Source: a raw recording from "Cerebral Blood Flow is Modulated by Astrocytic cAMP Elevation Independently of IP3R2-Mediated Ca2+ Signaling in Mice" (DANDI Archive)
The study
The authors ask whether a rise in astrocyte cAMP changes blood vessel diameter in mouse cortex, and whether that needs calcium release through the IP3 receptor type 2 (IP3R2). Astrocytes express bPAC, a bacterial enzyme that makes cAMP under blue light, delivered by AAV. IP3R2 knockouts serve as a comparison.

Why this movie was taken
It is one of several one-photon macroscope recordings of astrocyte cAMP in wild-type and knockout mice given a 1 s blue-light pulse; it was not chosen for what it shows. This mouse is an IP3R2 wild type, male, 18 weeks, awake. Somatosensory cortex is seen from above. Left: Pink Flamindo fluorescence in astrocytes (brighter when cAMP rises); vessels are dark and single cells are not resolved. Right: smoothed brightness change from the first 18 s (mid-grey none, white brighter, black dimmer; -12% to +12%). Blue light is on from 18.9 to 19.9 s; an even flash then is light leaking into the camera. The clip is an excerpt, 0 to 119.2 s, 150 frames 0.8 s apart, each averaging 4 raw frames. Motion and bleaching are not corrected; blood volume, movement and bleaching also change brightness. Scale not recorded.

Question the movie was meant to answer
Does astrocyte cAMP signal change around the blue-light pulse in a wild-type mouse and, if so, when, where and for how long?

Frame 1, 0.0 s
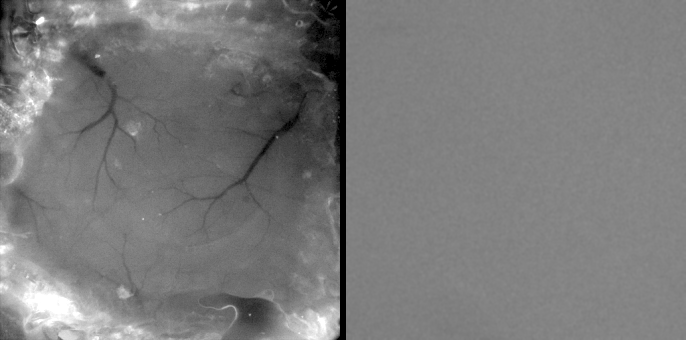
Astrocytes in this awake mouse's somatosensory cortex are at their pre-stimulus baseline, with no regional cAMP change under way. Their fine processes surround synapses, and their endfeet wrap the vessels, so they sit between neurons and blood supply. Normally, Gs-coupled receptors, such as those for noradrenaline, drive the astrocytes' own adenylyl cyclases to make cAMP, and phosphodiesterases break it down. Here bPAC adds a light-driven source that bypasses those receptors, and Pink Flamindo reports the result by brightening. This animal still has IP3R2, the main route for calcium release from astrocyte stores, so any crosstalk from cAMP to calcium is possible.

Pink Flamindo gives a diffuse glow across the exposed cortex, pooled from many unresolved astrocytes. Branching surface vessels stand out dark against it, probably because haemoglobin absorbs light and the vessels lie over the labelled tissue. The very bright rim is probably tissue and material at the window edge rather than high cAMP.

The change map is almost uniformly mid-grey, so brightness matches the 18 s average everywhere. That does not give the absolute resting cAMP level, which some bPAC dark activity could raise. The coming blue pulse tests whether cAMP rises above this baseline, and how fast it is cleared.

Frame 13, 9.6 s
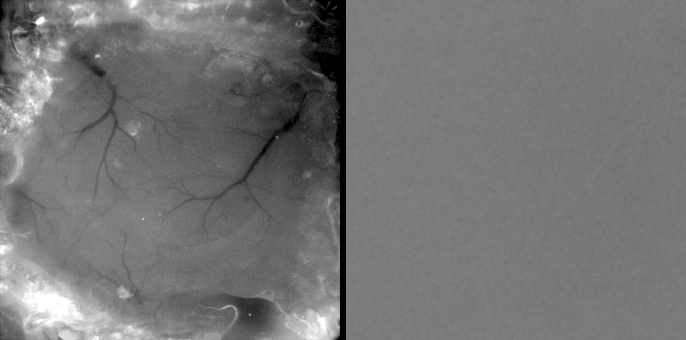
The astrocytes hold their resting cAMP balance through these ten seconds, with synthesis and phosphodiesterase breakdown apparently matched. Pink Flamindo brightness wavers by only about a percent either way across the whole cortex, with no lasting rise and no patch that brightens on its own. The slight dimming now is no larger than earlier wavering, so it should not be read as a fall in cAMP.

A barely visible pale streak follows the large vessel on one side of the window, where a faint dark trace appeared and vanished earlier. Such vessel-shaped traces probably come from small brain movements or changes in vessel calibre and blood content, both expected in an awake mouse, rather than from cAMP in the endfeet.

This flat stretch also shows no obvious spontaneous, arousal-like cAMP surge. It sets the noise level: a response to the blue pulse must exceed about a percent and outlast a few frames.

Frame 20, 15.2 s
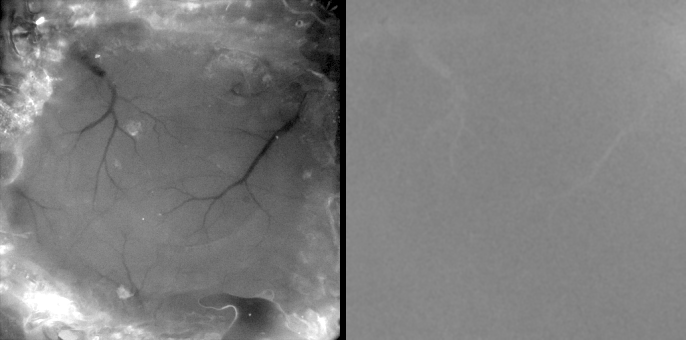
The surface vessels, rather than the astrocytes, probably drive the clearest change here, and the blue pulse has not yet come. Both large vessel trees stand out as pale branches at 15.2 s, after a faint dark trace along one of them at 13.6 s. Because the two separate trees brighten together and without obvious paired bright and dark edges, the cause is probably shared: slightly less light-absorbing blood as vessels narrow, or a small shift of the brain in depth that blurs the dark vessels. In awake mice, arousal or body movement can do both. Endfoot cAMP is a weaker explanation, since the pale lines follow the vessels themselves.

A diffuse brightening also appears at one corner of the window by 14.4 s. Its place at the edge favours movement or stray light, though a local cAMP rise cannot be excluded. The cortex between the vessels lightens by only about a percent or less, so a cortex-wide cAMP rise is not established. This baseline is less still than the earlier stretch.

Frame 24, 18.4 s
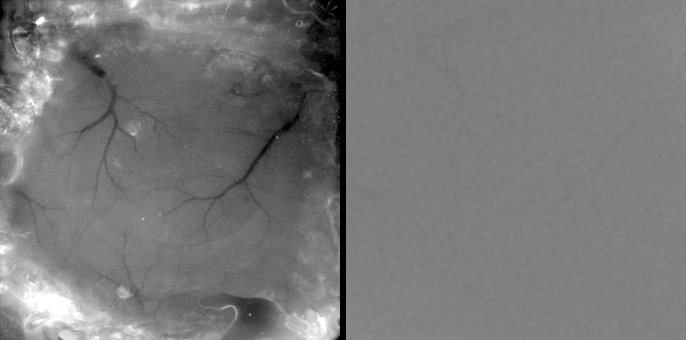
The astrocytes go into the blue pulse at their resting cAMP level, because the disturbance of a few seconds ago has fully reversed. The pale traces along both vessel trees are fainter at 16.0 s and gone by 16.8 s, and the bright corner fades with them. From then on, the cortex stays flat to within about a percent, with at most a barely visible dark trace along the vessels at 18.4 s.

This shared fading over a second or two weakens the idea of a local cAMP rise at the corner. Astrocyte cAMP would probably take longer to be cleared by phosphodiesterases, and it would not need to follow the vessels. A brief brain movement, perhaps with a small change in vessel blood content, explains both places better, though the frames cannot separate the two.

The pulse, due at 18.9 s, therefore starts from a quiet cortex, so a lasting rise after the flash would not simply continue this earlier event.

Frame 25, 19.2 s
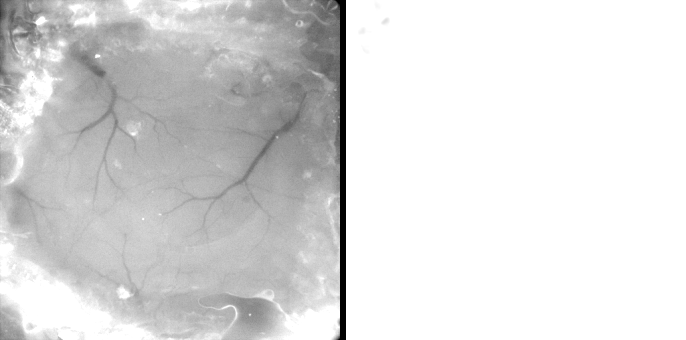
Blue light is now reaching the astrocytes and should be switching on bPAC, but this frame cannot show how much cAMP they are making. Cortex, vessels and the tissue rim all brighten at once and the change map saturates almost everywhere, as expected from leaked stimulus light; a Pink Flamindo response would be confined to labelled astrocytes.

In other work, the flavin-binding domain of bPAC responds to blue light quickly, and its cyclase stays active for several seconds or more in the dark. Synthesis has therefore probably begun and may outlast the 1 s pulse, with cAMP accumulating until phosphodiesterases catch up.

The large vessels keep their course, with no obvious change in calibre. Some fine vessels between them stand out more, probably because haemoglobin absorbs the blue light strongly, so this is not evidence of dilation. The test is whether brightness stays above the roughly one percent baseline wavering once the light is off.

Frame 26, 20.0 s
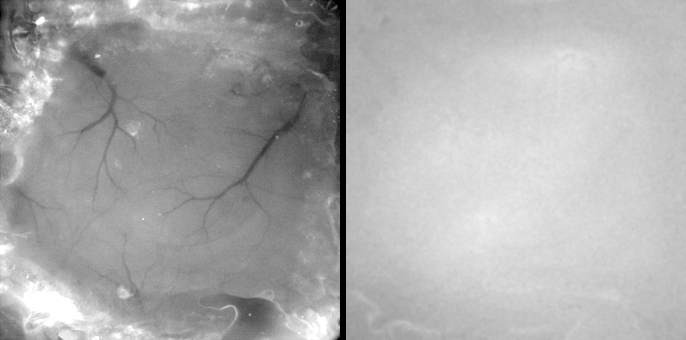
The astrocytes have probably begun to accumulate cAMP, but this frame cannot yet separate that rise from the end of the flash. The saturating signal has fallen to roughly 9% above baseline over central cortex and 5% at the rim, well beyond the earlier wavering of less than a percent. The pulse ended at 19.9 s, so because each frame averages 0.8 s, some leaked blue light is still included: even dark, apparently unlabelled material at the window edge remains brighter than before.

The rise is broad, strongest over central cortex and weaker toward the tissue rim. That fits many bPAC-expressing astrocytes making cAMP together, without a wave spreading from one site. The same pattern could come from uneven blue illumination, or from leaked light adding proportionally less to the already bright rim.

The surface vessels keep their calibre as far as can be seen, and no clear vessel-shaped trace stands out in the map, so altered blood content is not the main cause. Brightness that persists or climbs over the next few frames would point to Pink Flamindo; a rapid return to baseline would point to leaked light.

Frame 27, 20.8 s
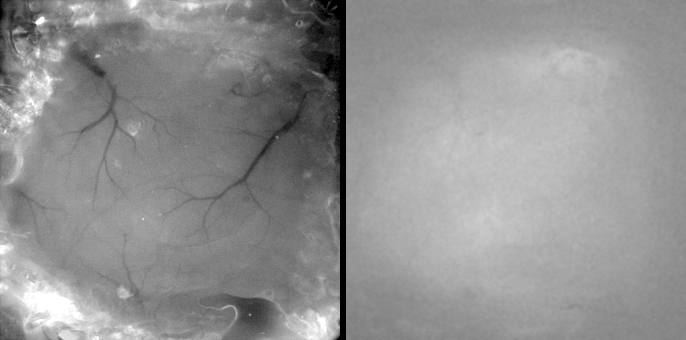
The astrocytes now probably hold more cAMP than before the pulse, because central cortical brightness stays about 5 to 6% above baseline in the first frame wholly after blue light ended. That far exceeds the earlier wavering. The drop from roughly 9% at 20.0 s is too quick and too even across the window to read as phosphodiesterase clearance; it marks the loss of leaked light from that frame's average.

What remains is strongest over central cortex and falls to about 1 to 2% toward the rim, as expected if labelled, well-illuminated astrocytes carry the signal. The surface vessels show no clear calibre change and at most a faint dark trace, so altered blood content does not explain a rise this broad.

A competing explanation is direct photoactivation of Pink Flamindo, because its parent protein mApple and the related sensor R-GECO1 can photoswitch. In purified R-GECO1 that state fades with a half-life of under a second [PMC3586699], and in cultured cells blue light alone changed Pink Flamindo little [PMC5544736]. A plateau or renewed climb would therefore favour continued bPAC synthesis; rapid decay would favour photoactivation.

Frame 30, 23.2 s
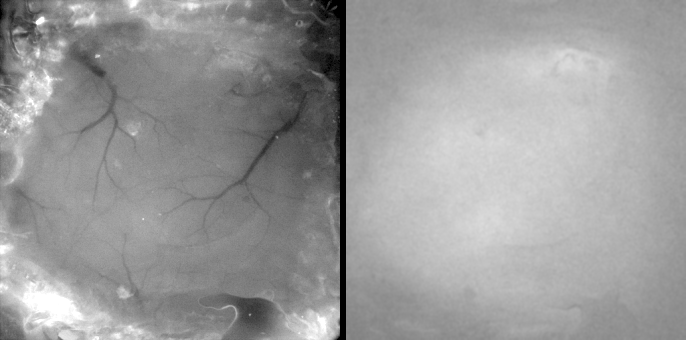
The astrocytes are probably still making cAMP at least as fast as phosphodiesterases remove it, more than three seconds after the blue light ended. Instead of decaying, Pink Flamindo brightness climbs again, from about 5 to 6% above baseline at 20.8 s to about 7% over central cortex now. Leaked light cannot explain a rise in the dark, and direct photoactivation becomes unlikely, since in the related R-GECO1 it fades within a second or so [PMC3586699]. Slow closing of bPAC's active state fits better: in oocytes its cyclase activity decays in the dark with a time constant of about 10 s [PMC8522238]. Part of this early climb could still be the sensor catching up, because Pink Flamindo can take up to about 5 s to reach its peak [PMC5544736].

The rise is shared across the window and still weaker toward the rim, with no front travelling from one site, so it looks like many astrocytes accumulating cAMP in parallel.

Faint dark traces along both large vessel trees appear at 21.6 s and have almost gone by 23.2 s. They resemble the pre-pulse movement or blood-content fluctuations, and do not show sustained dilation.

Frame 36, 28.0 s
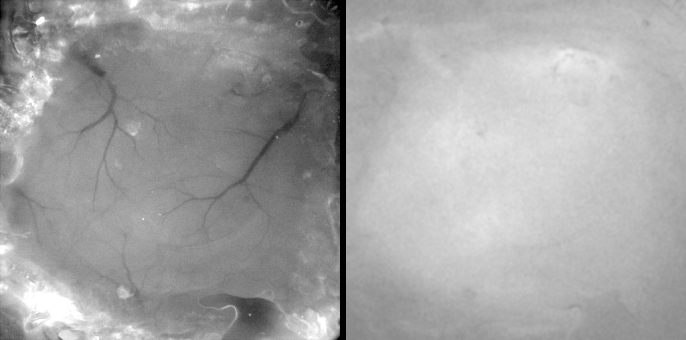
The astrocytes still hold raised cAMP eight seconds after the blue light ended, and most of the climb is already over. Central Pink Flamindo reaches about 7 to 8% above baseline by 24 s and is about 8% now, so synthesis by the slowly closing bPAC probably roughly matches breakdown by phosphodiesterases. Direct sensor photoactivation becomes a weaker explanation still, because the signal has not begun to decay, although sensor unbinding could also prolong it.

Part of the latest brightening is probably not cAMP. The rim gains about 1% at 27.2 to 28.0 s, just as pale and dark streaks appear at the window edge and the corner brightens by 2 to 3%, as in the disturbance before the pulse. Brain movement is the likeliest cause.

The vessels join in. Both trees darken at 24.8 to 25.6 s, lose that trace by 27.2 s and turn faintly pale at 28.0 s, most clearly along one trunk. A swing from dark to pale within about three seconds fits brief changes in movement, focus or blood content; sustained dilation is not evident. A small patch near the window edge stays brighter than its surroundings, perhaps through stronger expression or altered tissue.

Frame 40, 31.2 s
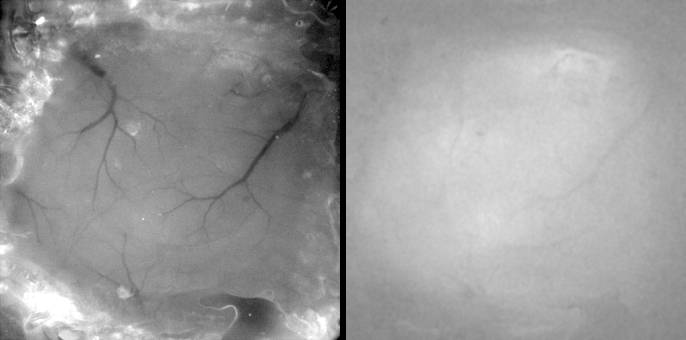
The astrocytes keep their cAMP raised eleven seconds after the light pulse, and the rise has levelled off. Pink Flamindo over central cortex stays at about 7.5 to 8% above baseline, with no clear climb or decay. Synthesis by the slowly closing bPAC is probably now close to balanced by phosphodiesterase breakdown, although a sensor near saturation would also look flat.

The extra brightness toward the rim recedes by 31.2 s, after the edge streaks fade, which supports brain movement as its cause. What remains is the central rise, plus the small bright patch, which keeps its place.

The vessel disturbance runs through and then reverses. At 28.8 to 29.6 s the trunk of one tree is pale across its width and a thin pale edge follows the other, as a slight movement or focus change would give. By 31.2 s both trees instead show faint dark traces. More blood in the vessels or a focus change could do this, and so could the surrounding cortex brightening more than the blood-covered strip. No calibre change is clear, so a vascular response to cAMP is not established.

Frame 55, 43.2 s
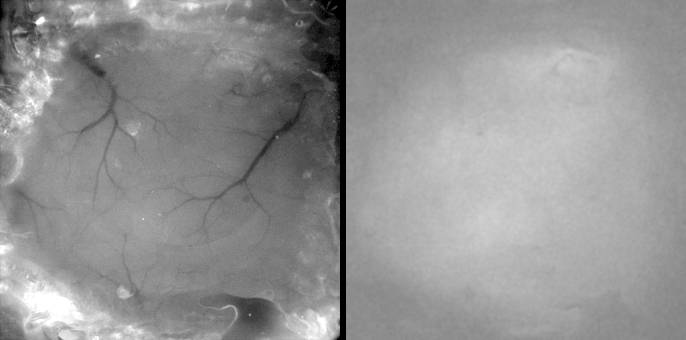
The astrocytes are probably starting to clear the extra cAMP, but slowly, with phosphodiesterases now slightly outpacing the waning bPAC. Central cortical Pink Flamindo holds its plateau of about 7.5 to 8% until about 40 s, twenty seconds after the blue light ended, then eases to about 6% at 43.2 s. In oocytes bPAC activity decays in the dark with a time constant of about 10 s [PMC8522238], so little synthesis should remain by the time the fall begins. The decline is shared across the window, with the centre still highest and no travelling front. The rim also dims, so bleaching or changed blood content may contribute.

The faint dark traces seen at 31.2 s stay along the vessels, darkest at 32 to 33 s, until 41.6 s, then weaken and are almost gone by 43.2 s. Part of this darkening is expected if the blood-covered strips brighten less than the surrounding sensor-rich cortex. The stronger phases may add slightly more blood or a small focus shift. The trunks do not measurably widen while the traces last, so dilation in response to cAMP is not supported, though a change of a few percent could be missed.

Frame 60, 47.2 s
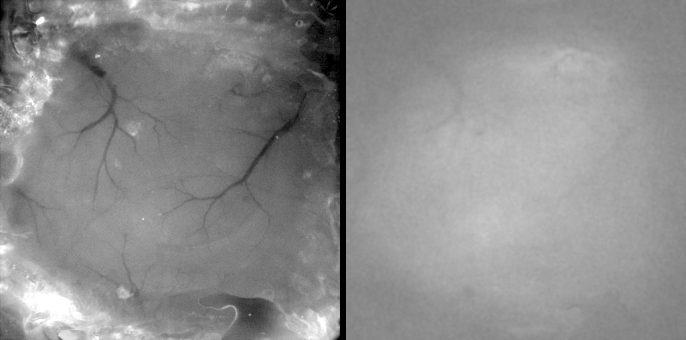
The astrocytes continue to clear cAMP slowly, yet 27 s after the blue light ended they still hold about two thirds of the plateau signal. Central cortical Pink Flamindo eases from about 6% above baseline at 43.2 s to about 5% now, after a slight wobble upward at 44.0 s. The fall since about 40 s now clearly exceeds the baseline wavering, so phosphodiesterases outpace bPAC. The whole window dims, but not in proportion: the outer cortex is already nearer half of its own, smaller rise, while the centre keeps more of its own. Lower peak cAMP toward the edge would clear sooner; a shared downward drift, which removes a larger share of a small signal, probably exaggerates the difference.

Faint dark traces return along one large vessel tree from 44.8 s, becoming clearer by 47.2 s, with a weaker one along the other tree. Vessel blood content is probably fluctuating, or the focus is shifting, rather than the vessels staying dilated. Slightly more blood could also absorb some cortical light and exaggerate the apparent cAMP decline. No calibre change is clear.

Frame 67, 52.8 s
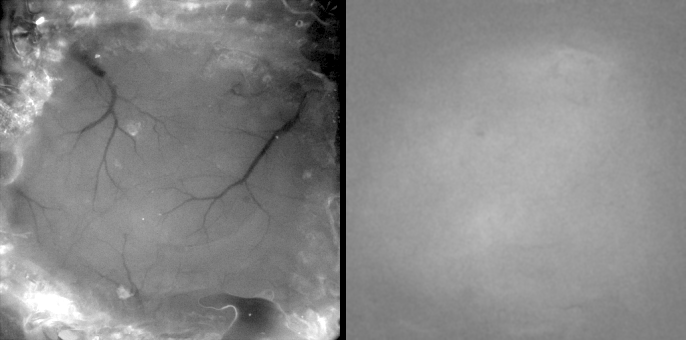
The astrocytes keep clearing cAMP gradually, and 33 s after the blue light ended they probably still hold a substantial excess. Central cortical Pink Flamindo eases from about 5% above baseline at 47.2 s to about 4% now, a little over half its plateau. The centre stays highest, while the outer cortex has already passed half of its own rise, so recovery runs slightly ahead toward the edge, where the response was weaker. This looks like weaker responses ending sooner rather than a signal passing between cells, and it fits phosphodiesterases outpacing a bPAC that has probably largely closed. The outer rim is now only about half a percent above baseline, and bleaching may account for part of the loss.

The vessels' dark traces flicker rather than build: they fade by 48.0 s, return along both trees at 51.2 s, and are almost gone by 52.8 s. Switching within a second or two favours small movements or focus shifts over sustained dilation, although brief changes in blood content remain possible. The cortical decline continues whether or not the traces are present, so blood absorption in these large vessels alone does not explain it.

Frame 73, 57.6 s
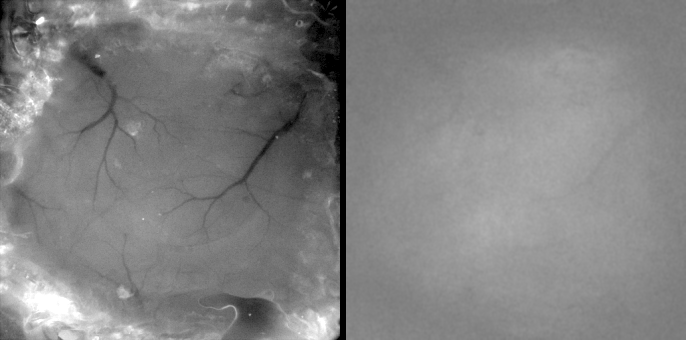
The astrocytes are still clearing cAMP slowly, and nearly 38 s after the blue light ended a little under half of the plateau signal remains. Central cortical Pink Flamindo slips from about 4% above baseline at 52.8 s to about 3% now. The outer cortex is further along, while the brightest central patch still stands out from its immediate surroundings almost as much as at the plateau, about 1%. Local astrocytes there probably made more cAMP, or report it more strongly, and they are falling by similar absolute steps to their neighbours instead of in proportion. Phosphodiesterases working near their maximum rate, or a sensor near saturation, could each give that pattern.

The outer rim now sits at about baseline, so bleaching or a shared drift probably pulls the whole window down. Using zero as the endpoint could therefore make cAMP recovery look more complete than it is.

Thin dark traces return along the large vessels at 56.8 to 57.6 s, as weak as earlier fluctuations and without visible calibre change, so they add no evidence for sustained dilation.

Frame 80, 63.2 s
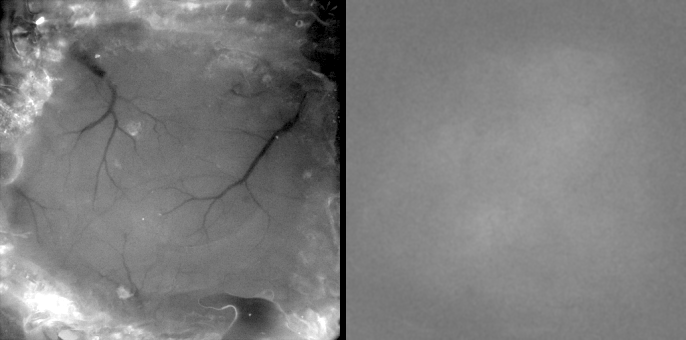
The astrocytes probably keep about a quarter of the plateau signal 43 s after the blue light ended, as phosphodiesterases continue to bring them back toward rest. Central cortical Pink Flamindo holds at a little over 3% above baseline until 59.2 s, then slips to about 2% by 63.2 s. That is still well clear of the pre-pulse wavering of about half a percent, and the pattern supports it: central cortex remains brighter than the rim in the same broad area that rose after the pulse, with the same brightest patch inside it.

The rim lies at or slightly below baseline, so bleaching or drift probably still contributes to the decline, and the true return to rest could lag behind the apparent one.

The thin dark vessel traces vanish at 58.4 s, return briefly along both trees at 60.0 s and are weak again by 61.6 s, while the cortex goes on dimming. Blood in the large vessels therefore does not explain this latest loss, and the vessels show no sustained dilation.

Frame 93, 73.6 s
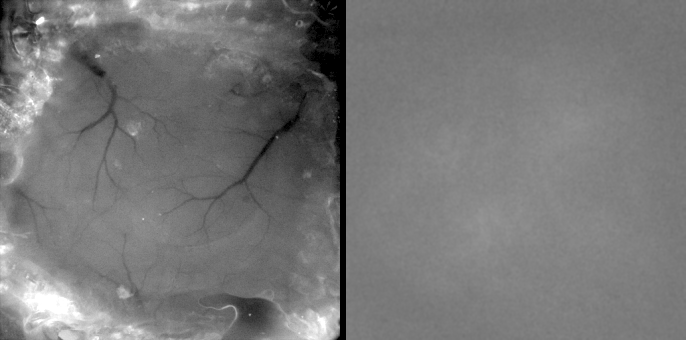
The astrocytes are probably approaching their resting cAMP level nearly 54 s after the blue light ended, with phosphodiesterases having removed most of what bPAC made. Central cortical Pink Flamindo stays near 2% above baseline until about 68 s, then eases to about 0.7% by 73.6 s, close to the pre-pulse wavering. Three faint, ill-defined brighter areas remain in the central cortex, and they now carry the best evidence for leftover cAMP. They match places that stood out at the plateau, and the strongest has lost about a third of its contrast with its surroundings, as slow clearance would give. They could mark astrocytes that made more cAMP, clear it more slowly or carry more sensor; uneven bleaching is possible but would not need to copy the response.

The outer rim sits slightly below baseline, so bleaching or drift probably still lowers the whole window, and a small cAMP excess could be hidden at this level.

A thin dark trace along one large vessel at 68.8 s fades by 72.0 s, like the earlier brief fluctuations, while the cortex goes on dimming. The vessels again show no sustained dilation.

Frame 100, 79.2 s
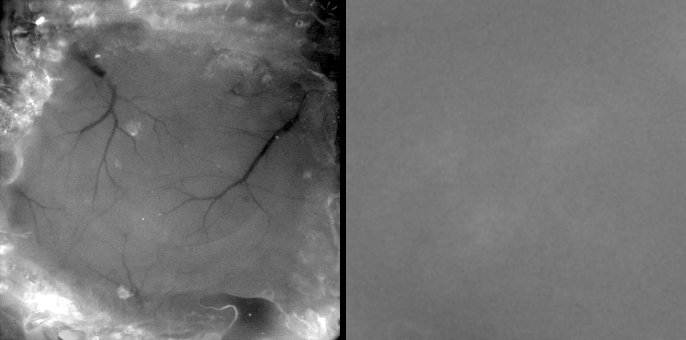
Most astrocytes are probably back near their resting cAMP level about 59 s after the blue light ended, but a few central groups probably are not. Average Pink Flamindo signal over central cortex slips from about 0.7% above baseline at 73.6 s to slightly below zero now, while the rim sits about 1% below baseline.

The faint brighter areas in central cortex keep their places and still hold roughly half or more of the local contrast they had at the plateau. Because that contrast is shrinking within the area that responded, slow clearance of remaining cAMP explains it better than fixed differences in bleaching. Local contrast also resists the shared drift that pulls the average down. Reaching zero on average therefore does not date the end of the cAMP response.

No vessel-shaped trace or calibre change appears, so blood in the large vessels does not account for this last dimming. A slight brightening at the window edge from 78.4 s is more likely movement than cAMP.

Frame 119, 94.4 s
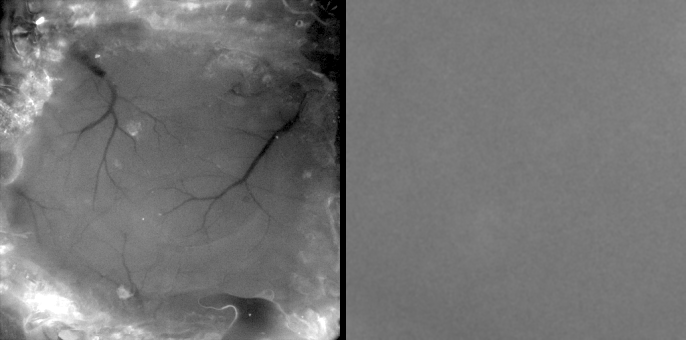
The astrocytes are probably very near resting cAMP by 94.4 s, about 75 s after the blue light ended. Central cortical Pink Flamindo averages about half a percent below baseline, and the brighter areas that had kept their places have almost merged with their surroundings. One very faint patch still holds about a third of its plateau contrast. This fading favours slow clearance of leftover cAMP over fixed bleaching differences.

The vessels account for most of the change, in two separate episodes. Both trees pale and peak at 85.6 s, nearly fade by 88.0 s, then pale again to a second peak at 90.4 s and lose the trace by 92.8 to 94.4 s. The window corner brightens by about 2% with each. The same pairing came before the pulse, so arousal or movement, with less blood in the vessels or a small focus shift, explains it better than a delayed cAMP effect. In other work a startling air puff raised astrocyte calcium but not detectable cAMP [PMC6981284], so brief arousal need not brighten Pink Flamindo. The small lift in average cortical brightness during these episodes probably belongs to them too. No lasting calibre change is clear.

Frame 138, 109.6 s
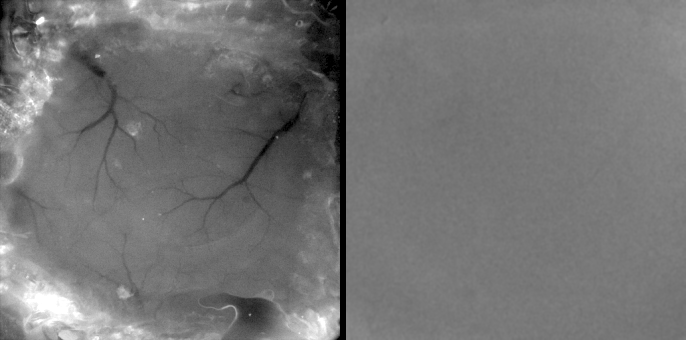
The astrocytes appear to stay at or near resting cAMP, about 90 s after the blue light ended. Central cortical Pink Flamindo is slightly less than 1% below baseline, and the last faint central patch, barely visible until about 102 s, can no longer be made out by eye at 109.6 s. Residual bleaching or drift still blurs the exact endpoint.

The main event is another vessel disturbance, in two steps. One large tree pales faintly from 99.2 s, both trees show at 100.8 to 101.6 s, the trace weakens at 102.4 s, and then both trees and their fine branches stand out at 104.8 s. It has faded by 107.2 s and is gone by 108.0 to 109.6 s. At its peak the cortex between the vessels dims by about 1%, and small pale and dark marks appear at the window edge. The large trunks look shallower and slightly broader, as softened focus or brain movement would give. Less blood probably contributes as well, because the vessels also absorb less in total and small bright specks stay sharp. Similar episodes occurred before the pulse and around 86 and 90 s, so this one need not be a cAMP effect, and no lasting calibre change follows.

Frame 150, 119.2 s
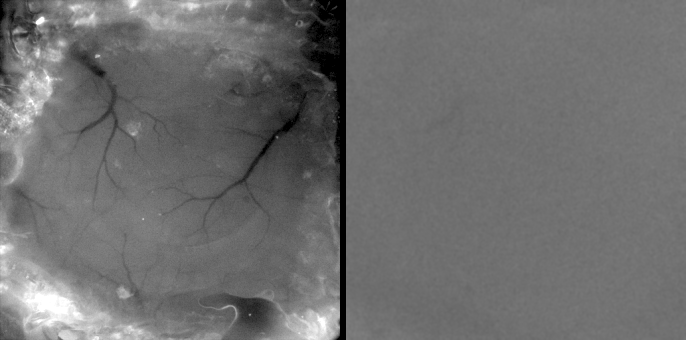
The astrocytes end the recording with no visible cAMP excess, about 99 s after the blue light ended. Pink Flamindo drifts to roughly 1 to 1.5% below baseline, and the rim dims along with the centre. With the central pattern gone, including the patch that lasted longest, bleaching or another shared drift explains this better than cAMP falling below rest.

A faint dark trace along one large vessel tree appears by 112.0 s, weakens at 116.0 s and returns by 117.6 s. It resembles the earlier fluctuations in blood content or focus, with no clear calibre change.

Overall, this wild-type mouse shows a broad, centrally strongest signal that climbs for a few seconds after the pulse, holds a plateau from about 24 to 40 s, halves by about 56 s and on average meets baseline near 80 s, while the brightest central patch fades into its surroundings only after about 100 s. bPAC-driven cAMP, slowly cleared, fits best, but drift blurs the endpoint, and proving the source would need a control without bPAC.

